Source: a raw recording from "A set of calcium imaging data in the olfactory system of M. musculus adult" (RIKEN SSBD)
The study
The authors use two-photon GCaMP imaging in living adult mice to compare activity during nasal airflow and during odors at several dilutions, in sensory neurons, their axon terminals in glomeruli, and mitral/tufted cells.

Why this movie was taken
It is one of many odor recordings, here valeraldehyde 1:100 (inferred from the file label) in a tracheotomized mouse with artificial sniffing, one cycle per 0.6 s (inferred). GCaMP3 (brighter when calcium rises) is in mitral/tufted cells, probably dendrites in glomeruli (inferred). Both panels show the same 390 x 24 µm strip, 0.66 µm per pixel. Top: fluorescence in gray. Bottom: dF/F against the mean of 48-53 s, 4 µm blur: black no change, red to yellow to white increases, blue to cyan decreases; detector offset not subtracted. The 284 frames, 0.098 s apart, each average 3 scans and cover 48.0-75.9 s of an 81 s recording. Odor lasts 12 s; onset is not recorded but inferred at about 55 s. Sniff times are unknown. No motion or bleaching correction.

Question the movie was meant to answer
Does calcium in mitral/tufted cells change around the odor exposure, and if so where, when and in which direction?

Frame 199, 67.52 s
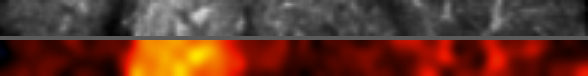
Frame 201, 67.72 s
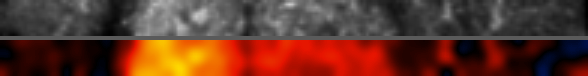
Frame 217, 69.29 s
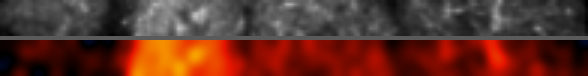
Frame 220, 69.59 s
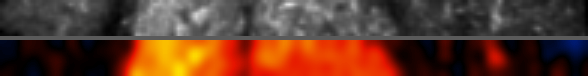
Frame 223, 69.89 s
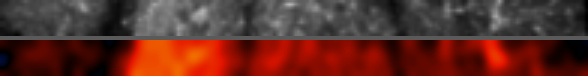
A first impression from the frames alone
The least sniff-locked glomerulus brightens when its neighbours fall quiet, then stays raised for over 8 s. Seen: calcium rises across the second domain at 67.52 s, in the same few frames in which the first, third and last fall after the missed odor pulse. By the notes it reaches about 59% at 68.31 s, and it is still near 25% at the end. Its borders are sharp and its tufts brighten in place, so scatter or a shared brightness change does not fit. Known: GCaMP3 decays in a fraction of a second and odor-off responses are uncommon. Inferred: release from lateral or periglomerular inhibition, a true off-response, or self-sustained firing. A high-affinity receptor still seeing residual odor is the main rival, but it does not easily explain an increase at odor end.

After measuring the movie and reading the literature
One smell relay brightens as the odor stops
In one mouse's smell center, one of four imaged relay stations, already moderately active during a 12-second odor, became about a fifth more active as the odor ended and was still raised when the recording stopped, in all four repeats; why is untested.

The cause cannot be decided here: no sensory-terminal, dilution, odor-duration or drug movie was available. What follows is one glomerulus, in one mouse, in four of four trials.

Four glomeruli (clusters of dendrites sharing one receptor type's input) lie in the strip. During valeraldehyde the first, third and last follow each artificial sniff strongly; the second shows a moderate, nearly steady rise. When the odor stops, the first and last drop to near baseline with time constants of 0.20-0.34 s. The second brightens instead.

The first reader's numbers hold: 0.58 at 68.3 s and 0.25 at the end. Over whole sniffs the gain is 21, 19, 21 and 16% in the four trials, averaging 0.089 against a largest trial-averaged in-odor step of 0.048. Single trials are weaker: two are matched by about a tenth of in-odor steps for some window lengths. In one trial odor began and ended about one sniff late and the step moved with it. Because duration was constant, a fixed delay from onset is not excluded.

Display processing is unlikely to have made it. Averaging three scans (0.1 s) and a 4 µm blur cannot raise one domain while its neighbors fall; motion is under 0.05 µm, and scatter has the wrong sign.

Several measurements narrow the claim. The domain is already excited, so this is an increment. It exceeds every earlier in-odor sniff for only one to five sniffs, then falls slowly. Its right quarter shows no step. The third domain does not fall quiet: it dips briefly and stays raised, decaying more slowly than the second. The long tail is therefore shared; only the step is particular to the second.

I favor, at 45%, a mitral/tufted glomerulus restrained at this concentration and recovering as odor thins. Such non-monotonic glomeruli are common (PMC11908152), and late, stepwise recruitment at odor onset fits restraint. Inhibition was not measured, and the antiphase sniff rhythm is shared by the third domain outside odor, so it proves nothing. The main rival, 33%, is sensory input that itself recovers as odor thins and lingers; contrary to the first reader, residual odor can explain an increase if responses fall at high concentration. Imaging sensory terminals or a dilution series would decide.

The nearest opened paper, PMC3578271, reports odor-end responses in 2% of glomerular regions. New here is only the combination: an increment on an existing response with a tail of many seconds. The source paper was unavailable. I rate it a repeatable new case of a known kind.

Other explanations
1. The change is already in sensory-neuron input: firing or release that drops at high concentration and recovers as odor thins, plus lingering odor. About 33%. For: G3 also stays raised in 4/4, suggesting a shared upstream tail; explains step and tail together. Against: G1 and G4 are near baseline within about 1 s, so residue must be low. Not separable here.
2. True off-response or persistent M/T firing generated in the bulb. About 18%. For: decay 8-12 s vs 0.20-0.34 s in neighbors; persistent discharge is known from titles cited by PMC8059884. Against: a pure after-discharge need not step up at odor end. Odor duration was never varied in the movies available, so locking to odor end rests on the one-sniff shift in one trial, in which onset shifted too; a fixed delay from onset is not excluded.
3. Artefact (motion, focus, scatter, color scale, averaging). Under 3%: checks.
4. Chance. Under 2%: a check.

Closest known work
Nearest opened: PMC3578271 (passages). Mouse glomerular layer: 2% of 91 responding glomerular regions and 3% of responding cells gave OFF responses, with odor duration varied for an example cell. Same: glomerular calcium rise at odor end. Differs, and what is left as new: here the rise is an increment of about a fifth on an existing M/T response, followed by a tail of many seconds.
PMC11908152 (opened, passages): M/T glomeruli that respond less at high concentration, nearly half of the population; inhibition between glomeruli in the model. Same: proposed mechanism. Differs: dose series, no odor-end increase found in the passages read.
PMC8059884 (opened, passages): glutamate input to M/T dendrites can rise slowly or return slowly to baseline after odor. Differs: glutamate, no increase at offset in the passages read. It cites Matsumoto 2009 (odor-induced persistent discharge of mitral cells) and Patterson 2013 (odor afterimage); neither was opened (PMC3761593 not in the collection), so only titles are evidence.
PMC3610170 (opened, passages): apparent offset responses in awake mice from sniff bursts. Here the sniff-locked rhythm does not change (1.66-1.67 Hz).
PMC5890244, PMC5517565, PMC4219419, PMC9352350 (opened): nothing on M/T odor-end increases in the passages searched.

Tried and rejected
Motion, scatter, saturation and repeated frames were tested and rejected as causes; a first motion script failed on a library argument and was rerun. Non-integer sniff windows were replaced by whole-sniff windows with a resampled null; the result held. 'Neighbors fall quiet' was rejected for G3. Antiphase as evidence of inhibition was rejected because G3 shares that phase outside odor. Relating step size to neighbors' fall across trials was not attempted with only four trials.

